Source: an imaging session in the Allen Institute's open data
# After the water: motor cortex cells that are busiest once the job is done

One neuron in this mouse's motor cortex was wired to a water spout. By firing, it could bring the spout within reach. The mouse earned water on a little over half of the trials, and the neuron showed only weak signs of getting better. The striking activity belonged to its neighbours, and it came afterwards. Water set off a loose succession among ten cells that unfolded over about six seconds, mostly after the tongue had stopped touching the spout. Another neighbour changed much more slowly. It fired most of the time before the task, was silent for the task's first minutes, and later tended to return when water had been absent for a while.

## The circuit and the task

The cells lie 125 micrometres deep in primary motor cortex, in the upper part of layer 2/3. Excitatory neurons in this layer combine sensory and frontal input and pass their output to the deeper cells that project to the brainstem and spinal cord. In this four-month-old male, excitatory neurons made the calcium indicator GCaMP6s, which brightens when a cell fires and fades over about a second. Twenty-five cells chosen by the experimenter were imaged about 19 times a second, through four minutes of rest and 22 minutes of task. Activity is given as percent brightening over a cell's baseline, and "active" means at least twice as bright as baseline.

The mouse sat head-fixed in a tube. At the start of each trial the water port withdrew and a tone sounded. Whenever one cell, the conditioned neuron, was brighter than a fixed threshold, the port stepped closer, faster the brighter the cell. Nine steps within ten seconds, about six millimetres, made water available to the next lick. The port then stayed where it was until the next trial, which began after a pause, once the conditioned neuron was quiet. The mouse earned water on 55 of 95 trials. In a larger study of this task, mice typically improved within tens of trials, and the conditioned neuron increased its activity more than the cells around it (Daie and colleagues, 2026, preprint).

All measurements below come from this one session. The names given to single cells describe what they did here and do not imply cell types.

## Water starts a six-second succession

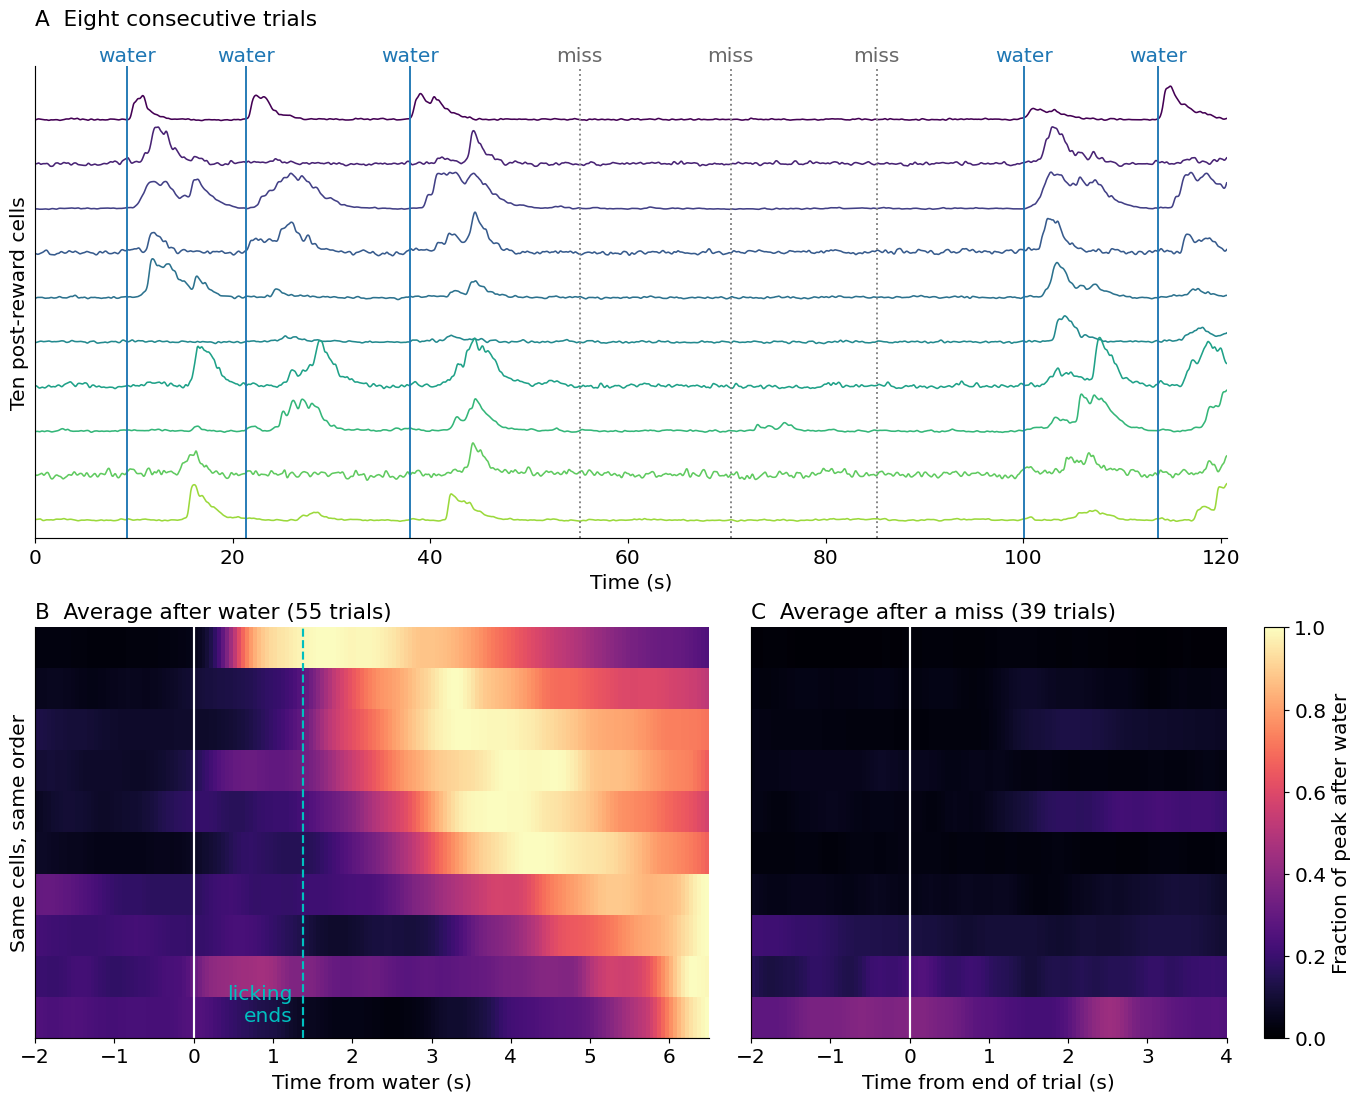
The mouse licked its reward at about 7.6 licks a second, and the bout ended a median of 1.4 seconds after the water arrived. The next trial typically began 6.9 seconds after the water, and about two seconds sooner after a miss. That apparently empty interval separated the cells sharply. Near its end, ten of the 25 were brighter after a reward than after a miss, and five were dimmer (each p < 0.001).

The ten came on at different times. On a typical trial, the first reached half its peak 0.6 seconds after the water. Two followed at 2.0 seconds, three at around 3 seconds, two at a little over 4 seconds, and the last two at 5.2 and 5.6 seconds. Nine of the ten therefore typically did most of their rising after the lick bout had ended. Their average order was nearly identical in odd and even trials (rank correlation 0.95). The indicator's slow fading cannot produce this pattern, because fading prolongs a signal but does not start a new one seconds later.

The signals were large, with typical peaks of 150 to 890% depending on the cell, and most were concentrated in this interval. The median member was active for 37% of the time between a reward and the next trial, against 4% during trials and 0.5% of the rest period. A recording made only at rest would have classed most of these cells as nearly silent.

The succession was loose, however, and a typical reward recruited eight of the ten. The first six cells each took part after 41 to 52 of the 55 rewards, whereas the last two took part after only 32 and 24. Individual cells also varied in timing by a second or more. This looks more like the stages of a behaviour than like a clock. My guess is that the cells follow what a mouse does after drinking, such as swallowing, working the jaw and settling its body, through feedback or copies of motor commands. None of those movements was measured.

## An approach cell fires before the first contact and quits when water comes

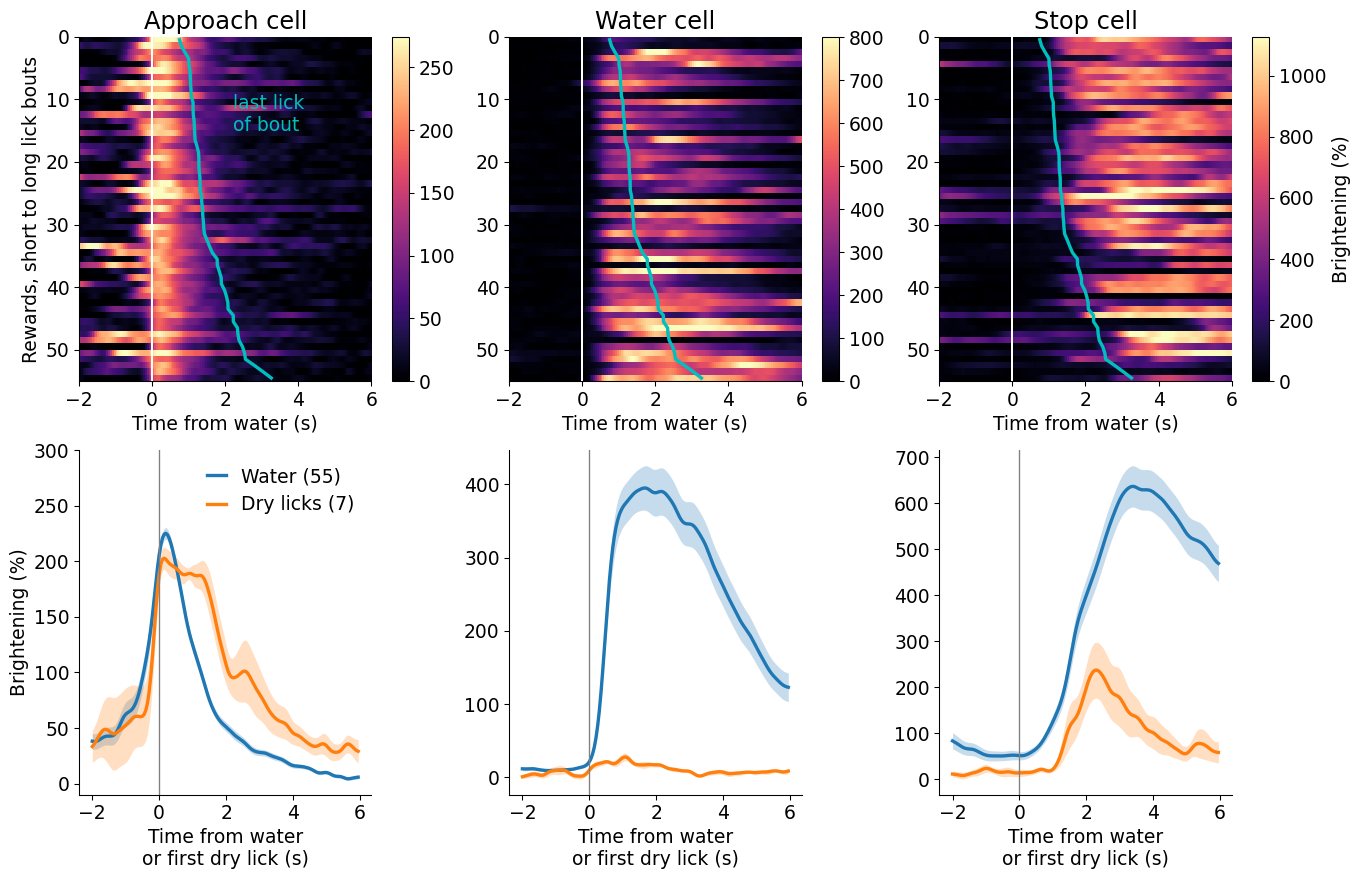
Three cells divided the act of drinking between them. Seven missed trials help to tell them apart, because on those trials the port stopped just short and the mouse licked it briefly, usually for under a second, without getting water.

The approach cell, which was not one of the ten, fired as the mouse went for the port. It was halfway to its peak about 0.15 seconds before the tongue first touched, and it was active at 62 of 63 first contacts. Its initial response was much the same for rewarded and dry licks, 227% and 208%.

It was not simply following the conditioned neuron. Measurement noise often nudged the port forward while the conditioned neuron was quiet, which provided an accidental test. Such steps raised the approach cell by less than 10% on average over the first six positions. The seventh step raised it by 29%. The eighth raised it by 135%, and was accompanied by licking in 17 of 18 cases. The cell responded most when the port came within reach, although nearly a third of its transients, mostly smaller ones, came without any contact.

Nor did it simply follow the tongue's contacts. One to two seconds after the water it had fallen to 81%, and it fell just as far in the 14 bouts in which licking went on for more than two seconds. At the same delay after a first dry lick it still stood at 164% (p < 0.0001), when contacts had all but ceased. The cell seems to belong to reaching for water and to drop out once drinking starts. It could carry a command to extend the tongue, or the touch of the nearby apparatus on the whiskers. Since licks that fell short were not sensed, its lead over the first contact does not show that it leads the movement.

## One cell keeps time with the water, another with the end of licking

The water cell, first of the ten, took over as the approach cell faded. It responded to 50 of 55 rewards, and its average response reached about 400%. Dry licking, with about half as many contacts in the first second, produced at most 36% around a second after it began. The cell's response was somewhat larger in long bouts, but its timing ignored how long the mouse went on licking: each extra second of licking shifted its rise by 0.0 seconds (95% interval −0.1 to 0.1).

The stop cell behaved in the opposite way. It responded after 52 of 55 rewards and reached half its peak a median of 0.47 seconds after the bout's last lick. Each extra second of licking delayed it by 0.84 seconds (interval 0.52 to 1.11). In the figure its activity begins along the sloping line that marks the end of licking. It also fired after five of the seven dry bouts, though more weakly and briefly. Three other members of the ten tended to start later after long bouts.

What looks like one reward response thus has at least two sources, one tied to the arrival of water and one to the end of an action. The first could reflect fluid in the mouth, the movements of drinking, the click of the valve or the value of the reward, which this task cannot separate. For the second there is a precedent elsewhere in the motor system: cerebellar Purkinje cells change their firing before lick bouts end, and perturbing them can stop licking (Gaffield and colleagues, 2022). The stop cell rises mostly after the last contact, so it more probably reports the stop, or serves the next movement, than causes it.

## The same reward has different aftermaths

If the ten cells shared one signal whose strength varied with arousal or the pleasure of the drink, they should be strong and weak together. They were not. Between 3 and 5.5 seconds after the water, the stop cell traded off against the water cell (rank correlation across rewards −0.53) and against a later member of the succession (−0.57). Those two rose and fell together (0.65). After some rewards the pair stayed bright and the stop cell barely responded. After others the stop cell dominated.

I found this opposition by looking across all pairs, but it held separately in each half of the session (−0.60 and −0.62 for the stop cell and the later member). It was unchanged after allowing for trial number, bout length and measured brain displacement. It is easily overlooked, because across the whole recording those same two cells were positively correlated (0.29), both being active after rewards.

Two small groups of excitatory cells might compete through shared inhibitory neurons. A plainer possibility is that the mouse sometimes kept working its mouth and sometimes moved on, with each group following one of those behaviours. The licking points that way. The opposition between those two cells was strong (−0.84) across the 20 rewards after which the tongue still touched the port beyond two seconds, and weak (−0.24) across the other 35. The cells' prominence in these seconds may then come from movements that a lick sensor only glimpses.

## The last trial carries into the next, partly through the port

The population still reflected the previous outcome when the next trial began. From the 24 neighbours' activity just before the port withdrew, with the succession still under way, that outcome could be read correctly on 90 of 94 held-out trials. It could still be read on 78 of 88 trials two to three seconds after the tone, although by then lingering indicator signal probably contributes.

One of the ten gave a fresh response at the start of a trial, averaging 130% after a reward and 10% after a miss. This looks like a memory of the water, but the response followed how close the port had been left. It was absent when the port withdrew from seven steps or fewer, 43% from eight, 113% from nine and 175% when a fast approach had carried the port further still. Once position was allowed for, reward added nothing reliable, although the two are hard to separate because nine steps always brought water.

A cell outside the ten responded after both outcomes, by 132% after rewards and 68% after misses. It began to rise before the tone, as the port started to withdraw. Among rewarded trials alone, it too responded more when the port had overshot than when it had stopped at nine steps (195% against 110%, p < 0.001). My guess is that both cells register the apparatus sweeping back from the face. In the larger study, a pole on the port signalled its position to the whiskers.

Layer 2/3 motor cortex neurons are known to report success and failure in a reaching task (Levy and colleagues, 2020), and such signals could guide the next attempt. Here the last outcome brought no visible benefit. The mouse succeeded on 51% of trials after a reward and 67% after a miss, a difference within chance. Activity before the trial predicted the coming outcome with only 56% accuracy, where chance is 50%.

## A rest cell is silent for minutes, then fills the gaps between rewards

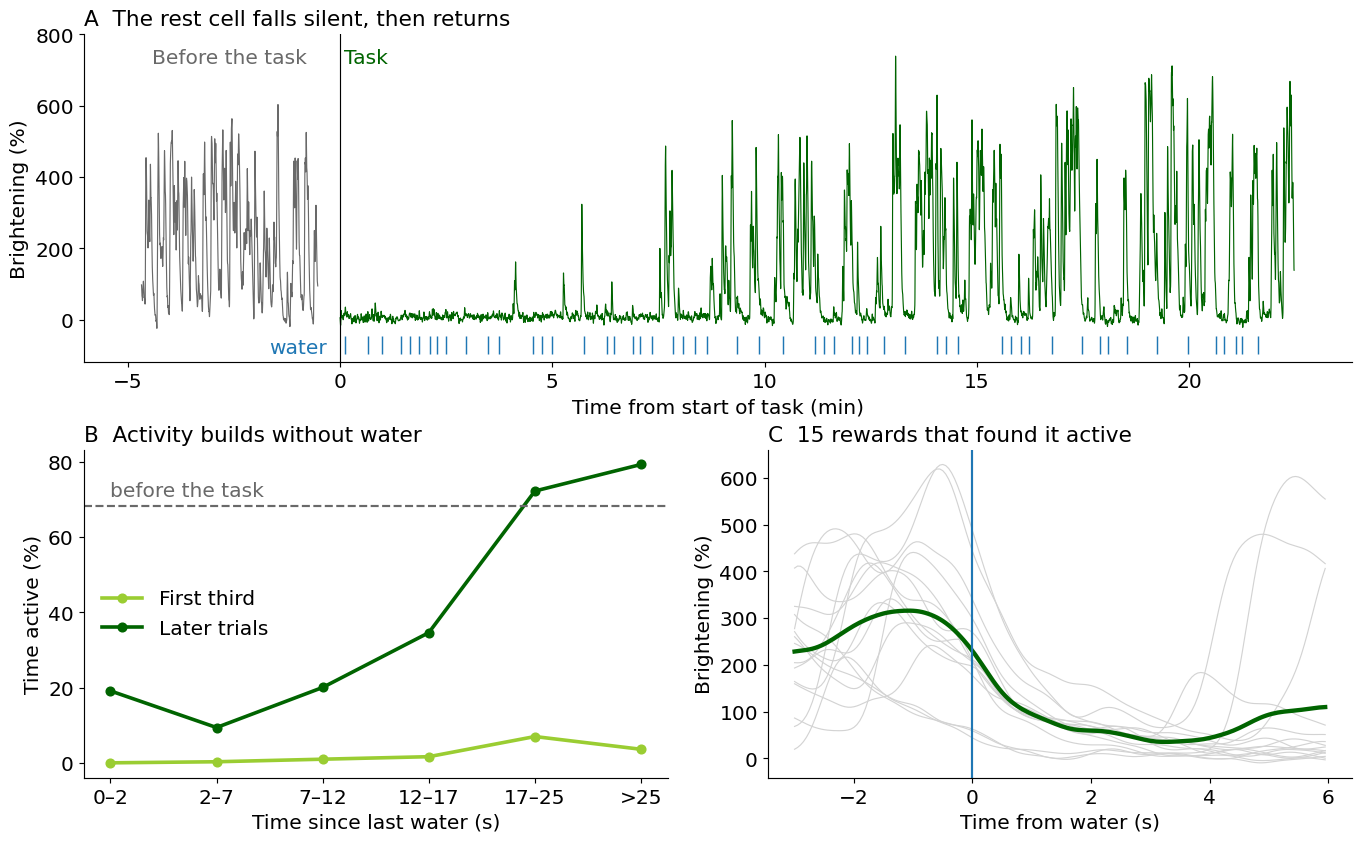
One cell was active for 68% of the rest period. When the task began, half a minute later, it was already silent, and it did not become active again for 4.1 minutes. It was active for 1% of the first third of the trials, 40% of the middle third and 47% of the last. A second cell came and went with it (correlation 0.57), rising from 3% to 18% active on a lower criterion suited to its smaller signals.

After its return, the rest cell fired in episodes that grew more likely the longer the mouse had gone without water. It was active 9% of the time at 2 to 7 seconds after a reward, 35% at 12 to 17 seconds and 79% beyond 25 seconds. Equally long waits in the first third left it almost silent, at 4%. It was active just before 15 later rewards and shut down after all 15, a few times only briefly. At comparable moments without a reward it shut down only 16% of the time. The decline began slightly before the water, and also followed three of the four dry bouts that found it active, so the port's arrival or the start of licking probably triggers it.

Movement of the brain is a serious rival here, because this cell's activity went with shifts in focus of a micrometre or two (correlation 0.49). Focus alone cannot explain it, though. At the same focal position the cell was active 3% of the time early in the task and 73% later. A change of posture or state that both moves the brain and releases the cell fits better.

Deeper motor cortex contains neurons that fire during quiet wakefulness and are suppressed during movement, when the slow swings in their membrane voltage shrink (Schiemann and colleagues, 2015). The rest cell may be a superficial counterpart. On that guess, the mouse began the task continuously alert and later relaxed between rewards as its thirst eased. Yet the cell did not forecast failure. In the later trials the mouse succeeded 52% of the time when the cell had been active beforehand and 56% when it had not.

## The conditioned neuron's apparent learning is partly a tougher task

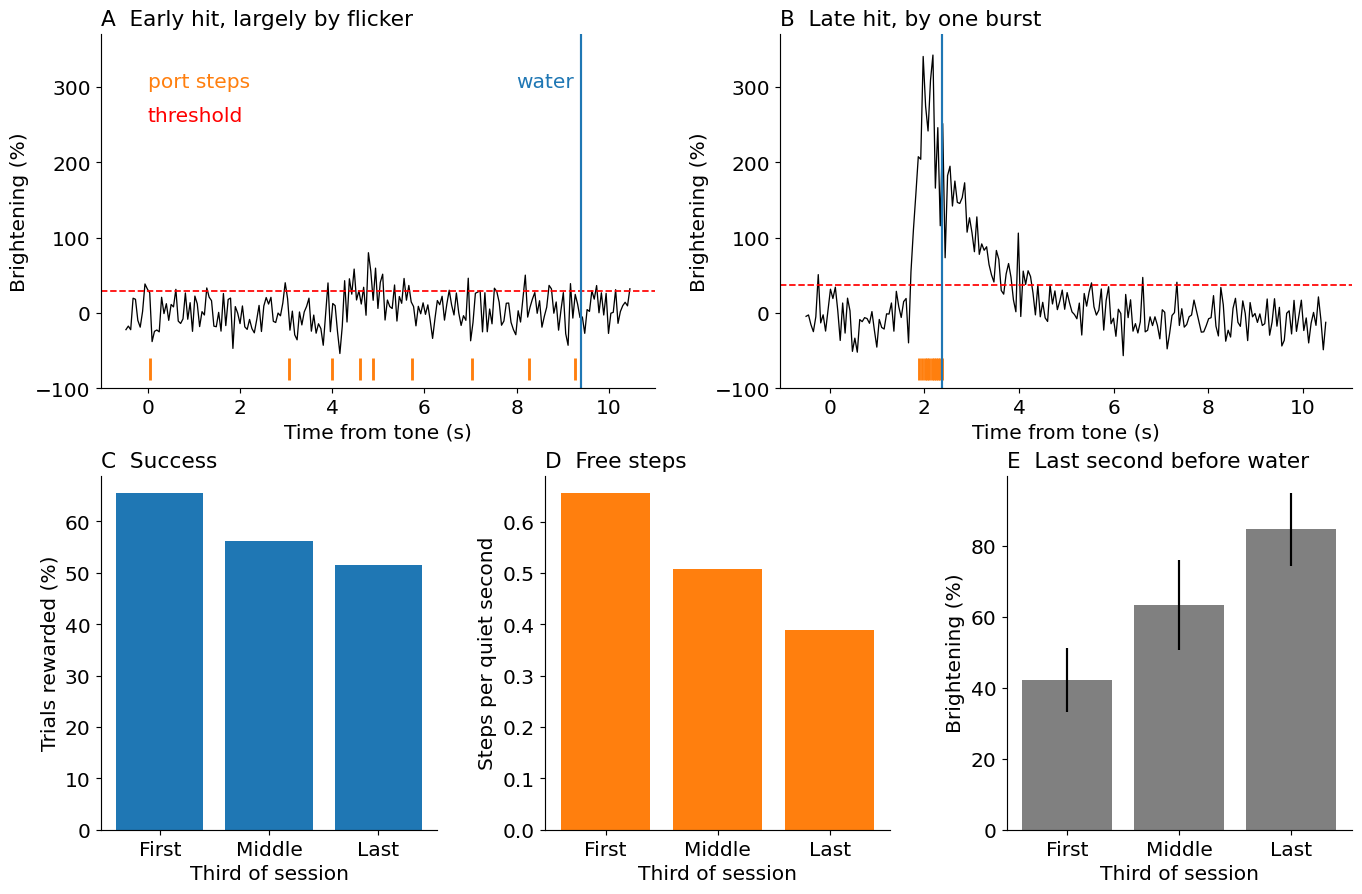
The conditioned neuron did control the port. Its brightness peaked less than a tenth of a second before the steps, throughout the session, and a transient of more than 50% occurred on 49 of 55 hits but only 9 of 40 misses. None of the 24 neighbours reliably rose ahead of its bursts, so whatever triggered them probably lay outside this sample.

By one usual measure, the cell learned. Its activity in the second before water doubled from 42% in the first third to 85% in the last, an upward trend matched only by the rest cell. Yet success went from 66% to 52%, a decline within chance, and the cell's mean activity during trials, misses included, showed no reliable trend.

The cell was dim, and its threshold lay within reach of frame-to-frame noise. In all, 47% of the port's steps came while it showed no clear transient. These free steps would rarely have won a trial alone, but they let a small burst finish the job. Over the session the cell's baseline faded by 6%, as most of its neighbours' baselines also faded, while the threshold stayed fixed. Free steps fell from 0.66 to 0.39 per second. Late rewards therefore needed bigger bursts, and bursts before rewards would appear to grow even in an unchanging cell.

Replaying the trials in shuffled order against the same fading baseline produced about half of the observed trend (rank correlation 0.22 against 0.44). The remainder was borderline, with p about 0.05. The cell's resting activity would have won roughly 30 to 45% of trials, depending on the baseline assumed, but four minutes of rest held too few bursts to tell this apart from the 58% it achieved. Its bursts were also at best loosely matched to the trials. Trials placed at arbitrary times would have yielded about 50 rewards (95% range 43 to 57), close to the actual 55.

The conditioned neuron's bursts may thus have grown a little, but it did not clearly learn to fire more or when to fire. One possible reason is that, with nearly half of the port's steps unrelated to its bursts, the feedback said little about which cell had earned the water.

## What this patch of cortex shows

In this small sample, the largest and most dependable signals concerned the mouse's dealings with the water: reaching for it, receiving it, finishing, and going without. Different cells marked each stage, on timescales from a fraction of a second to many minutes. The cells were hand-picked, so their proportions should not be extended to the whole layer. Their signals also include some light from surrounding tissue, although the weakly responsive cells showed no shared brightening after rewards. The task included a slot for light stimulation after every trial, but neither the records nor the fluorescence show that any was delivered, and misses brought no succession. The main open question is how much of the succession is a memory of the outcome, and how much is motor cortex following quiet movements of the mouth and body.

